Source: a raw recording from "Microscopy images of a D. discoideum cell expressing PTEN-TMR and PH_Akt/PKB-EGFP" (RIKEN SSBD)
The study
The authors image phosphatidylinositol lipid signalling at the membrane of living Dictyostelium discoideum amoebae, apart from actin-driven movement and cell-to-cell cAMP signalling. Cells are in 5 µM latrunculin A (blocks actin polymerization) and 4 mM caffeine (suppresses cell-to-cell cAMP signalling), with no cAMP gradient.

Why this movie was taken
It is one of two replicate recordings made on different days; there is no untreated control. It shows a field of many cells in a single spinning-disk confocal plane. Green: PH domain of Akt/PKB fused to EGFP, a probe that binds the membrane lipid PIP3. Magenta: the PIP3 phosphatase PTEN labelled with tetramethylrhodamine (TMR), imaged about 0.5 s after green. Overlap looks white. Channels are scaled separately, so their brightness cannot be compared. There are 360 frames, 5 s apart, from 0 to 1795 s; the field is 171 µm wide (0.333 µm per pixel). Images were lightly smoothed and shown at fixed contrast, without drift or bleach correction. No stimulus during the movie is reported; strain and time since drug addition are unknown.

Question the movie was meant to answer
Without a cAMP gradient and with actin polymerization blocked, how are the PIP3 probe and PTEN distributed in each cell, and does either distribution change over 30 min?

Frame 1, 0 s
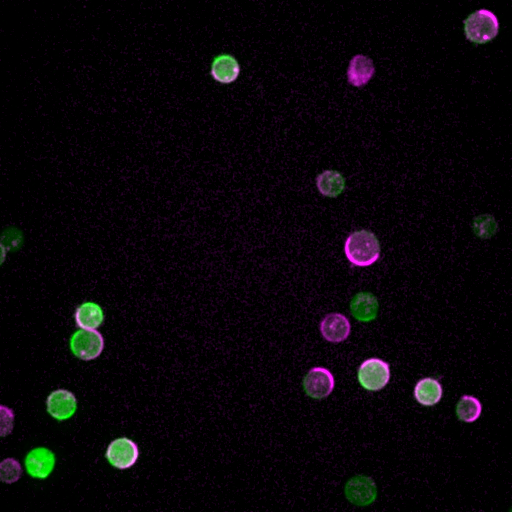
Dictyostelium amoebae carry a lipid switch on the inner face of the plasma membrane. From other work, PI3-kinase makes PIP3 from PI(4,5)P2 and PTEN converts it back. PTEN itself binds PI(4,5)P2-rich membrane and is lost where PIP3 builds up, so the two states tend to exclude each other. In a crawling cell PIP3 marks the front and PTEN the sides and rear. Here latrunculin removes actin-driven protrusion, which fits the nearly spherical cells, while caffeine suppresses cAMP relay. The test is whether the lipid circuit can still form and move domains by itself.

Several cells are already polarized in this first frame. In the largest close-up cell, PTEN occupies a sharply bounded crescent over about half the membrane and is depleted from the rest. Below it, another cell bears PTEN on one arc and the PH probe on the opposite arc, as mutual exclusion predicts. Other cells hold PTEN around the whole edge, or keep most of the PH probe in the cytosol, suggesting little PIP3 in this plane. Crescents point in different directions, even among neighbours, which argues against a shared external cue. Differences in overall brightness probably reflect expression or labelling; internal PTEN-TMR spots may be vesicles or trapped dye. Whether domains move cannot yet be judged.

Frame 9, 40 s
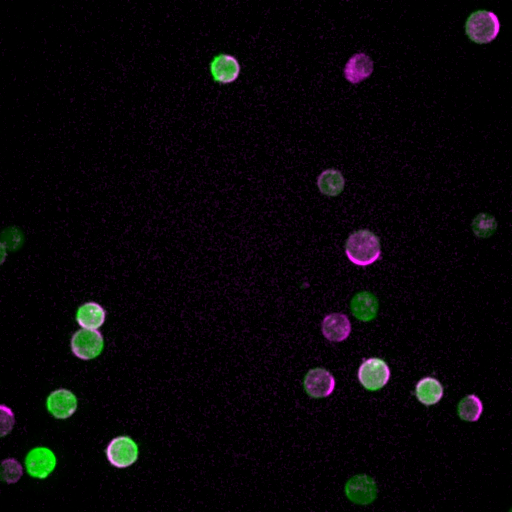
The PTEN and PIP3 domains move within 40 s in cells that barely change shape or position, so the lipid pattern is dynamic without actin-driven protrusion. In the largest close-up cell, one end of the PTEN crescent retreats while the other stays nearly in place. Unequal motion of its ends argues against simple rolling of the cell. In the cell at the lower left of the close-up, and in one at the field's edge, PTEN shifts clockwise. An isolated cell elsewhere turns its PTEN and PH arcs counterclockwise together, keeping them roughly opposite. PTEN also changes sides in both cells of the touching pair. These mixed directions fit independent, cell-autonomous circuits.

Probably PI3-kinase raises PIP3 at one border, displacing PTEN, while PTEN re-binds at the other border and clears PIP3, so the domain travels by local exchange rather than by carrying membrane along. A single plane cannot exclude domains tilting through it.

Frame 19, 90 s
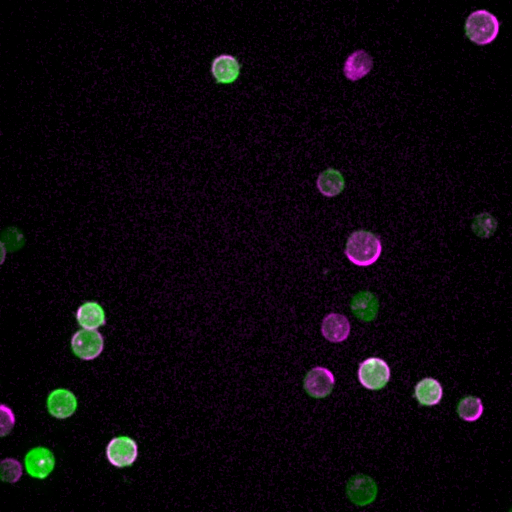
The lipid circuit can now be seen to create and erase PIP3 domains as well as move them. A cell above the largest PTEN-rich one begins with PTEN around most of its edge, then gains a PH-probe arc on one side while PTEN withdraws to the other, so it breaks symmetry without actin protrusion. The reverse happens in the lower cell of the touching pair: its PH arc fades and PTEN spreads around most of the edge. The isolated cell below that pair keeps its PH arc, which slides clockwise from the left to the top.

The pair's upper cell instead sweeps PTEN counterclockwise from its upper right to its left, with PH probe opposite. The isolated cell near the top keeps turning the same way, while the smallest crescent-bearing cell turns clockwise. Different behaviour in touching cells supports autonomous circuits.

This probably reflects an excitable system. From other work, the excitability lies mainly in Ras upstream of PI3-kinase, while PIP3 and PTEN exclude each other downstream (PMC10933043, PMC6432713). A domain leaving this plane could mimic loss.

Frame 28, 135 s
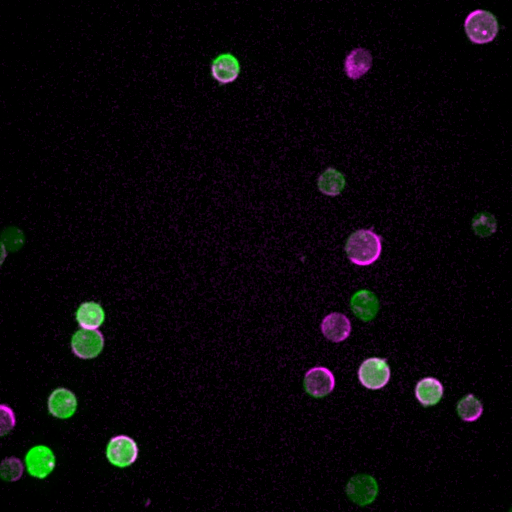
The lipid circuit now shows two ways of relocating a PIP3 domain: steady travel and apparent replacement. In the isolated cell near the top, the PH-probe arc passes counterclockwise from the lower right, along the right side, to the top, while PTEN takes over the bottom. It covers over a third of the perimeter in 45 s without cell rounding or shape changing noticeably. The touching pair's upper cell turns the same way, PTEN passing from its left side to the contact with its neighbour.

The PTEN-rimmed cell below them behaves differently. PTEN first has a gap at the top, then is low at both top and bottom, and finally closes over the top while PH probe marks the bottom. That sequence suggests a second PIP3 domain ignites opposite the old one, which PTEN then clears; perhaps the older region has become refractory, as expected for an excitable circuit. A domain crossing above or below this plane remains possible. The PH ring inside the pair's upper cell at 135 s may be an internal membrane, but its origin is unclear.

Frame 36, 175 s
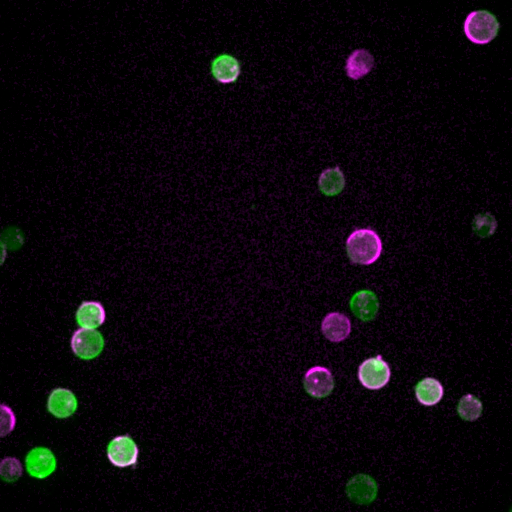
The lipid circuit keeps its domains turning through these 40 s in several cells that stay round. In the largest PTEN-rich cell, the crescent is lost at the bottom and extends up the right side and over the top. PTEN in the touching pair's upper cell moves from the contact up to its outer right side. Both turn counterclockwise, as does the isolated cell near the top, whose direction has now lasted across several intervals. Persistence would follow if each domain leaves refractory membrane behind it.

The pair's lower cell becomes asymmetric again, with PTEN at the upper left and PH probe at the right, while the smallest cell's PTEN crescent fades within about 25 s. PTEN has probably detached there, though the domain may have left this plane.

One cell with PTEN around its rim grows a small PTEN-labelled bulge, perhaps a bleb, which shifts toward the top with the PH-rich spot beneath it. That cell may be rolling slightly, so rotation cannot be dismissed in every cell.

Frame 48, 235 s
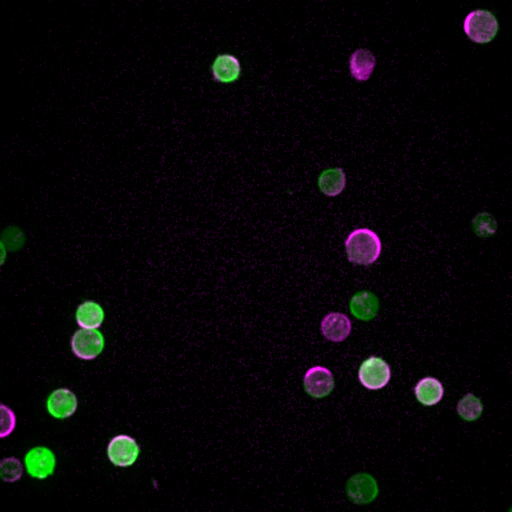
The touching pair's upper cell has now carried its domain through roughly a full circuit: PTEN continues counterclockwise from the outer right side, over the top and, after a faint spell near 195-200 s, down the left, returning to the contact it occupied at 135 s. The PH arc re-forms opposite, so a revolution takes about 100 s, as a self-sustaining travelling wave would if membrane recovers excitability before the wave returns. The isolated cell near the top turns the same way, moving PTEN from bottom to top.

Its period is not universal. The largest PTEN-rich cell advances its crescent only slightly, and another cell keeps PTEN at its top throughout. The pair's lower cell instead spreads PTEN around most of its edge, then regains a PH arc at the upper right, suggesting re-ignition.

In a PTEN-rimmed cell below and to the right of the pair, a bulge moves clockwise from lower right to lower left along with the lipid domains, then disappears. Rolling, or a bleb travelling with the PTEN-rich membrane, could explain this.

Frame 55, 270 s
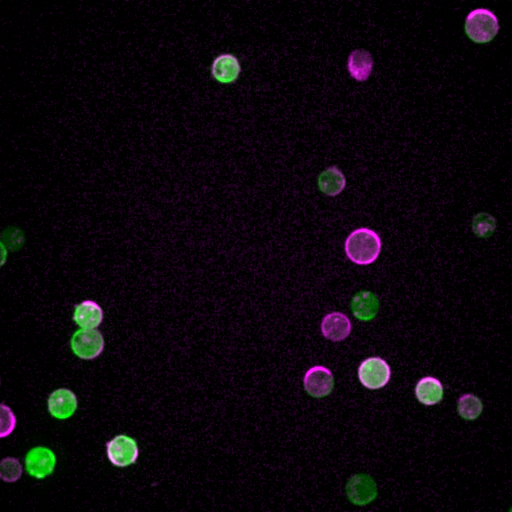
The lipid circuit breaks its own rhythm in the touching pair's upper cell. PTEN leaves the contact by about 245 s, reappears along the left and upper left, and by 250-260 s forms a cap on the top, ending at the upper right, while PH probe marks the lower membrane. This looks like a clockwise reversal or replacement, so the counterclockwise circuit reported earlier is not a fixed cycle. Its neighbour keeps a steady counterclockwise course, PTEN passing from left through the bottom to the right as PH probe takes over the left. The contact evidently does not synchronise them.

In the PTEN-rimmed cell below and to the right of the pair, PTEN at the top moves clockwise to the right while another arc occupies the left, leaving two PTEN arcs by 265-270 s. Competition for PTEN is therefore probably not strict enough to enforce one domain, although one tilted domain could cross this plane twice.

The largest PTEN-rich cell closes its lower-left gap, PTEN now lining its whole edge, as expected if its PIP3 domain is extinguished or leaves this plane.

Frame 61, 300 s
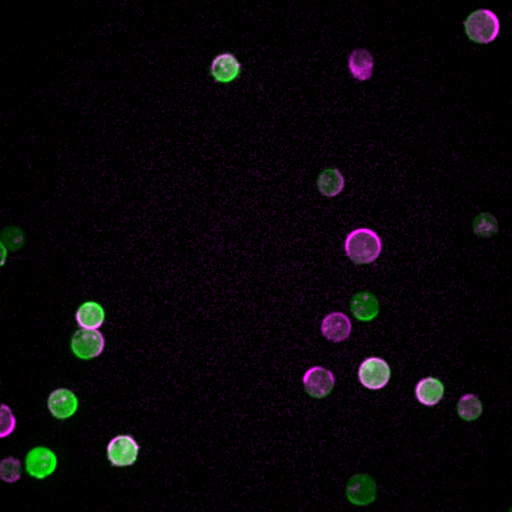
The touching pair's upper cell now completes a clockwise half-turn: PTEN slides from the top, down the right side, and reaches the contact by about 290 s, while PH probe takes over the top. Because PTEN passes through the right side, this supports true travel in the reversed direction. Its neighbour keeps its counterclockwise course but more slowly, PTEN creeping about 55 degrees from the lower right onto the right side while PH probe holds the left. In the field's upper-right corner, a cell also turns PTEN clockwise from top to right.

The largest PTEN-rich cell breaks symmetry again. Its closed PTEN rim thins at the bottom from about 290 s and is open there by 300 s, with only faint PH signal in the gap, so PIP3 is probably re-igniting. The cell previously showing two PTEN arcs resolves to one on the left as PH probe brightens on the right, suggesting two domains are a transient state. Two nearby PTEN-rimmed cells stay nearly uniform, as expected if they sit below the ignition threshold or their domains lie outside this plane.

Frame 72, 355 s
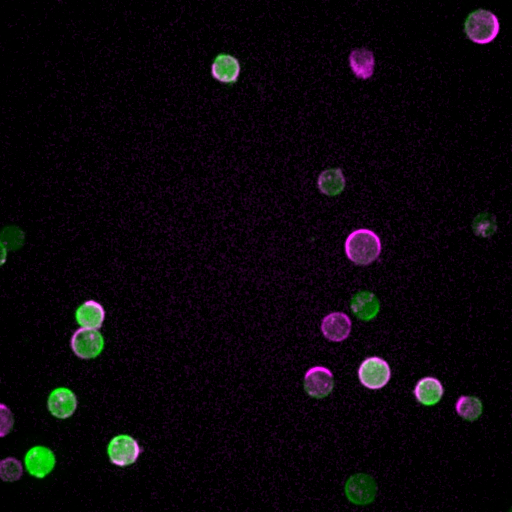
The touching cells now carry their lipid domains in opposite directions at once. In the upper cell PTEN continues clockwise from the contact, up the left side and over the top to the upper right, returning to the top about 75 s after its last visit. Its neighbour continues counterclockwise, PTEN swinging from right through top to left while the PH probe goes to the bottom and right. Rolling against each other like gears could also give opposite senses, but the lower cell's internal PTEN spots stay mostly in its upper half, which favours waves travelling through the membrane.

The isolated cell below turns its PH arc counterclockwise from right to top. The PTEN-rimmed cell beside it repolarizes the other way round: PH probe rises at the left while PTEN concentrates on the right, where a small bulge appears by 340-345 s, perhaps a bleb.

The largest PTEN-rich cell keeps its bottom gap open, PTEN there staying at about a third of its level at the top while a weak PH arc persists. The re-ignition I suggested therefore lasts, though the domain barely travels, probably because abundant PTEN holds its borders.

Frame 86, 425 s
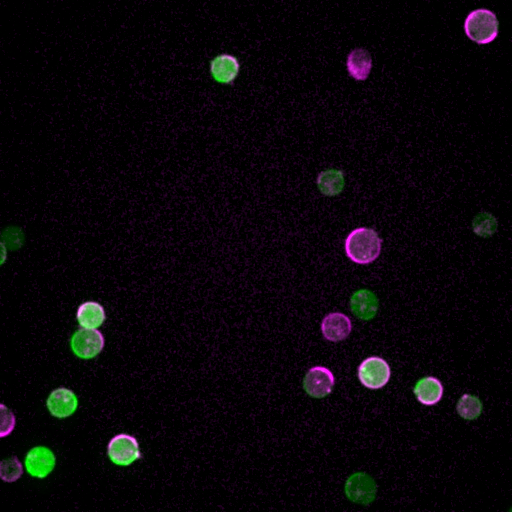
The touching cells keep their lipid waves running in opposite directions, though the upper cell is only loosely periodic. In the upper cell, PTEN moves clockwise from the upper right through the contact at about 380-400 s and up the left side, reaching the top again by 425-430 s. That return takes about 100 s, against about 75 s before. Its neighbour's PTEN travels counterclockwise from left through the bottom to the right, with PH probe taking over the left. Its internal PTEN spots also shift, so they are a weaker argument against rolling than I suggested.

The bulge-bearing cell below offers another test. Its PTEN moves from right to top and its PH arc from left to bottom, while the bulge ends only slightly lower on the right. The domain therefore seems to slip past a surface landmark, as expected if PTEN unbinds and re-binds. Bulges also appear briefly at the upper right and bottom on the way, however, so they may be re-forming rather than staying.

The smallest crescent-bearing cell loses most of its PTEN arc, again by detachment or movement out of this plane.

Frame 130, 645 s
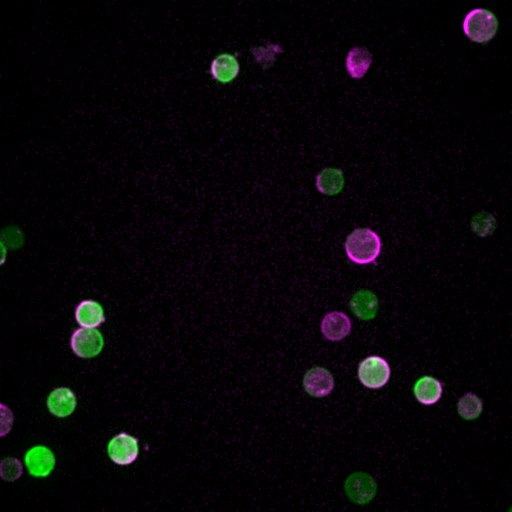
The lipid waves are still running after more than ten minutes, each cell at its own pace. In the touching pair's lower cell, PTEN continues counterclockwise from right, over the top, through the left and bottom, and back to the right by about 540 s. That is one turn in about 120 s, with PH probe opposite. The next turn slows, PTEN lingering on the left from about 600 to 645 s. The upper cell changes direction: its clockwise PTEN arc fades on the right by about 465 s, reappears on the upper left, and then turns counterclockwise for nearly two turns by 640 s, each taking about 75-80 s. Both touching cells now turn the same way, so their earlier opposite senses were not imposed by the contact or by gear-like rolling.

The largest PTEN-rich cell is slower: PTEN withdraws to the left, then shifts through the bottom to the right over about three minutes. In another cell, the PTEN crescent moves from top to right and fades by 610 s, probably by detaching.

In the bulge-bearing cell, PTEN moves from top to left by 500 s while the bulge stays on the right, further evidence against rolling. A PTEN-bearing speck beside it at 645 s may be a shed piece of that bulge.

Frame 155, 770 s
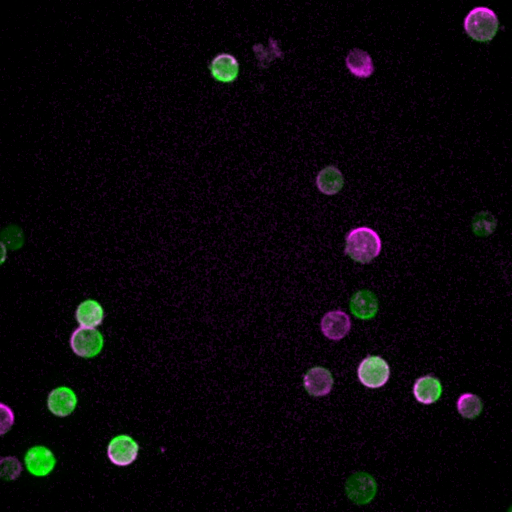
The touching cells keep independent lipid waves, the lower one steady in direction and the upper one not. In the lower cell, PTEN leaves its pause on the left and sweeps counterclockwise through bottom, right and top, returning toward the left by 770 s with PH probe opposite. That takes about 130 s from the left, but the pause makes the turn counted from right to right, about 535 to 705 s, last roughly 165 s, slower than the 120 s before. In the upper cell, PTEN goes clockwise from the upper left over the top to the lower right by 685 s, reappears on the left and slides counterclockwise to the lower left by 720 s. It then reappears at the upper right and runs clockwise again down to the contact by 770 s. Reappearance on the far side suggests repeated re-ignition rather than one unbroken wave.

The bulge-bearing cell carries PTEN counterclockwise from right to bottom in about 105 s, and the cell in the field's upper-right corner makes a similar partial turn, while the largest PTEN-rich cell advances only about a quarter-turn. Pace probably reflects each cell's balance of PIP3 production, PTEN and recovery.

The smallest crescent-bearing cell regains a strong PTEN arc, so its earlier fading was reversible, not just bleaching.

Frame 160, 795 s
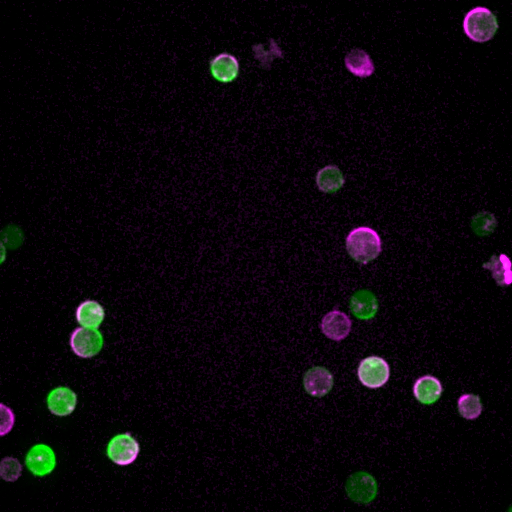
The lipid waves continue over these 25 s at the cells' separate tempos. In the bulge-bearing cell, PTEN moves from the bottom to the lower right as the PH arc shifts from top to left. That is roughly another quarter-turn counterclockwise, in keeping with its recent pace. The touching pair's upper cell is consistent with further clockwise travel, PTEN leaving the contact and gathering on the left and upper left, while its neighbour pauses with PTEN on the left. The largest PTEN-rich cell also holds its top-right crescent nearly still.

Below that cell, a PH-rich, PTEN-TMR-poor cell keeps a steady PH arc along its bottom while the arc's left end recedes. The same arc stood on the left earlier, so this is probably a slow counterclockwise passage of PIP3 rather than new build-up, and it runs although labelled PTEN is hardly detectable there.

The intensely TMR-labelled, ragged body arriving at the field's edge has no cell-like rim or PH-PTEN opposition. It is probably drifting remains of a lysed cell or dye-laden aggregate, so its arrival should not be read as PTEN recruitment. No neighbouring cell visibly reorients toward it.

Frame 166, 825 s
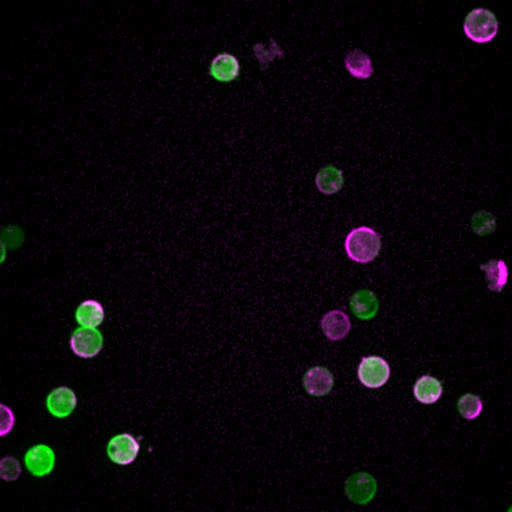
The lipid wave speeds up in several cells here. In the smallest crescent-bearing cell, PTEN runs counterclockwise from upper left through the bottom to the right, about half a turn in 30 s. Because it passes through each intermediate position, this is travel around the rim, opposite to the clockwise sense this cell showed early on. The cell in the field's upper-right corner carries PTEN from upper left to bottom in the same sense. The largest PTEN-rich cell leaves its pause, extending PTEN down the left while clearing it from the right. Probably the membrane ahead has recovered enough excitability for the PIP3 front to advance. The touching pair's upper cell continues clockwise to the upper right, so no common direction is imposed.

The cell next to the smallest one instead loses its bottom PH arc within about 10 s as PTEN fills in, probably by hydrolyzing PIP3, although the domain could leave this plane.

The TMR-laden body drifts farther in and still shows no PH-PTEN exchange.

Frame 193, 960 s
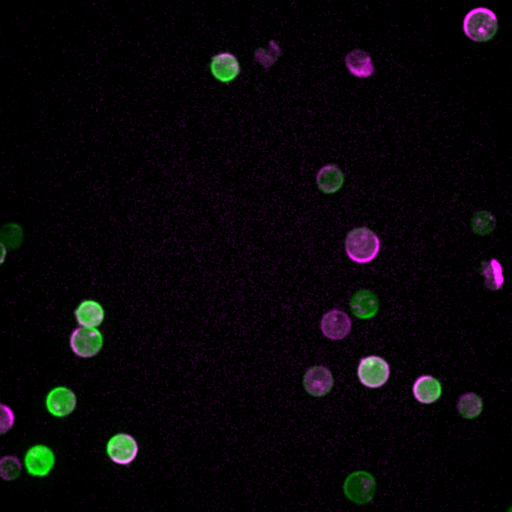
The lipid circuit re-ignites in the cell beside the smallest one, which had PTEN around most of its rim at the last note. A PH arc appears at its lower left by 870 s, then moves counterclockwise through the bottom to the right by 940-960 s while PTEN gathers opposite. Clearing PIP3 therefore did not silence this membrane: it probably recovered excitability and launched a new wave, although a domain entering from another plane could look similar.

The smallest cell does the opposite. Its PTEN backs up clockwise from lower right to bottom by 850 s, then fades within about 20 s, so its counterclockwise run was brief. The largest PTEN-rich cell carries PTEN from the upper left through the bottom to the lower right, mostly slowly but with a quick final shift after 940 s. The upper-right corner cell also turns counterclockwise, bottom to top.

The touching pair's lower cell returns PTEN to its left by about 955 s, roughly 160 s after its last visit and slower than its early 120 s turns. The upper cell meanwhile turns clockwise and reaches its top again at about 905 s, some 90 s after its last visit. The circuits show no general run-down.

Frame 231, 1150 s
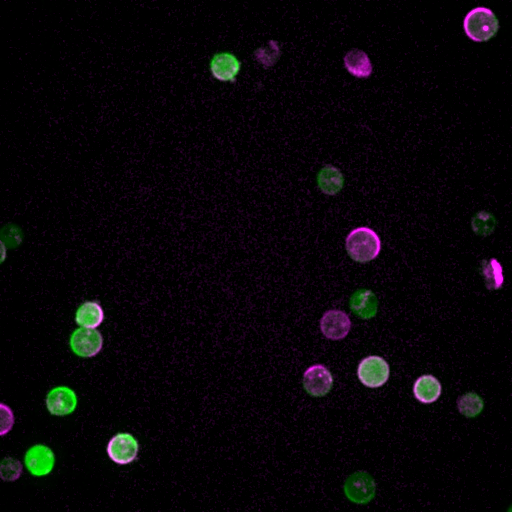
The smallest cell now re-ignites and sends its lipid domain through nearly a full turn. A PTEN arc reappears at its upper left by 990 s, passes counterclockwise through the left, bottom and right to the top by 1120 s, then is largely gone by 1150 s. Travel followed by loss suggests this circuit sits near the threshold for sustained waves: PTEN can re-bind and follow the front, but the pattern probably collapses when PTEN detaches. The domain could also leave this plane.

The largest PTEN-rich cell again moves unevenly. PTEN lingers at the bottom until 1025 s, shifts to the right by 1055 s, then creeps to the upper right. The upper-right corner cell completes about one counterclockwise turn. The touching pair's lower cell takes about 140 s per turn, close to its recent pace.

The PTEN-rimmed cell beside the smallest one polarizes several times but ends with PTEN around its whole rim. Two other cells stay nearly uniform, so drug exposure alone does not ensure waves.

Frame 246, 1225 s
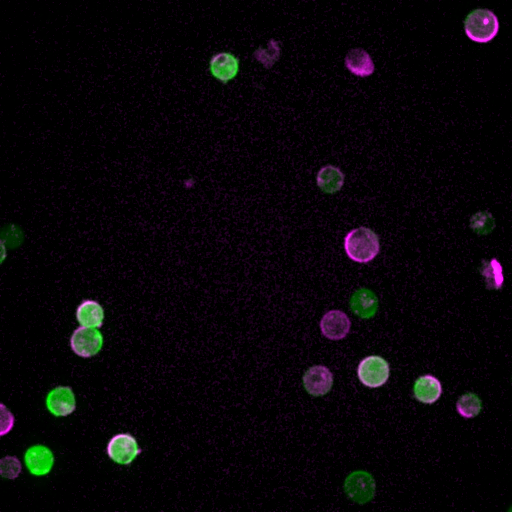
The lipid circuit keeps running past 20 minutes, and the bulge-bearing cell gives another test against rolling. Its PTEN stays mainly along the bottom and lower right until about 1200 s, then occupies the left and upper left by 1225 s, with the PH probe moving to the opposite side. A bulge seen from about 1175 s stays on the right throughout, so PTEN probably changed sides by unbinding and re-binding rather than by turning of the cell.

In the touching pair's lower cell, PTEN spreads from the right around most of the rim before a PH arc appears on the right, leaving PTEN on the left. Such a sequence looks more like PTEN clearance followed by re-ignition than steady travel.

The largest PTEN-rich cell and the upper-right corner cell keep turning counterclockwise, PTEN going from upper right to left and from upper left to bottom, respectively. The smallest cell regains PTEN at its lower left after its earlier loss, and its PTEN-rimmed neighbour repolarizes, so neither quiet state was permanent.

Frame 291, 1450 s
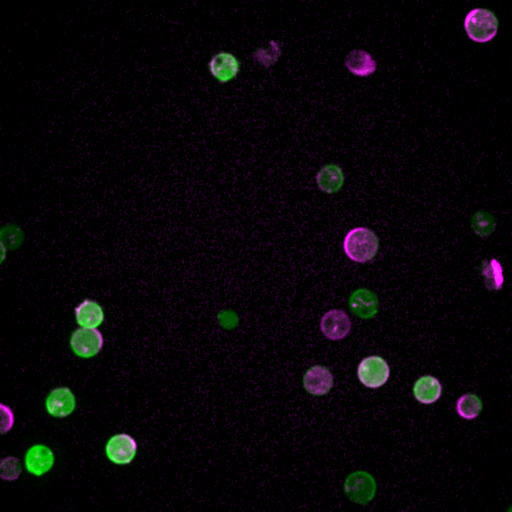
The lipid circuit still runs waves at 24 minutes, and its best timekeeper is the touching pair's lower cell. PTEN there goes counterclockwise from left and bottom to the right by 1300 s, over the top by 1375 s, back to left and bottom by 1410 s, then right again, with the PH probe opposite. That turn takes roughly 150 s, in line with the 140-170 s turns this cell has made since about 540 s, so it gives no sign of further slowing.

In the bulge-bearing cell, the waves reverse: after long counterclockwise travel, PTEN passes clockwise from the left over the top to the right by about 1290 s. The right-hand bulge is lost by 1375 s, and another stands at the top at 1410 s and is gone by 1450 s. Bulges that come and go are probably blebs, so I relied on them too heavily as landmarks against rolling.

The smallest cell loses its PTEN arc by 1260 s and regains one by 1410 s, another reversible quiet phase. A small cell or fragment newly in this plane holds PH probe evenly, without a rim or detectable PTEN, giving no sign of a PIP3 domain.

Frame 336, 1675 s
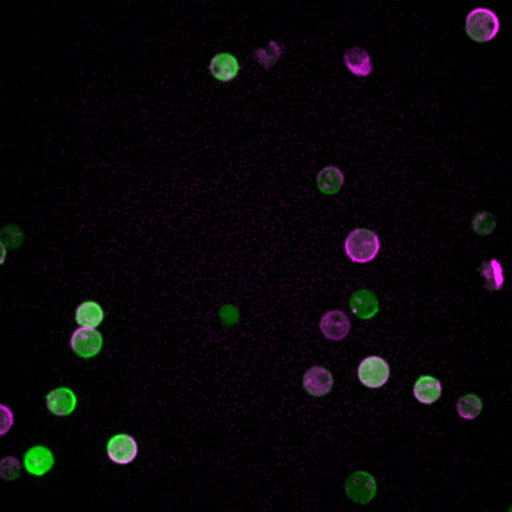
The lipid circuit keeps each cell's tempo at 28 minutes. In the touching pair's lower cell, PTEN runs counterclockwise from the right, through left and bottom, and back to the upper right by about 1600 s, with the PH probe opposite. This turn of roughly 155 s matches its pace since about 540 s. The upper cell's PTEN still swaps sides about every 30-40 s until 1600 s, sometimes by sliding and sometimes by reappearing opposite, so it stays faster and less regular than its neighbour. By 1675 s its PTEN arc is hardly distinguishable, through detachment or movement out of this plane.

In the bulge-bearing cell, PTEN goes from the lower right over the top to the left between 1560 and 1640 s. A PTEN-labelled bulge shifts only from upper right to upper left, then disappears. The domain thus outruns it, although a transient bleb is weak evidence against rolling.

The smallest cell enters an active spell. Its PTEN crescent slides clockwise from the left over the top to the right by 1500 s, fades by about 1530 s, re-forms on the left by 1560 s and crosses the top to the right again by 1640 s.

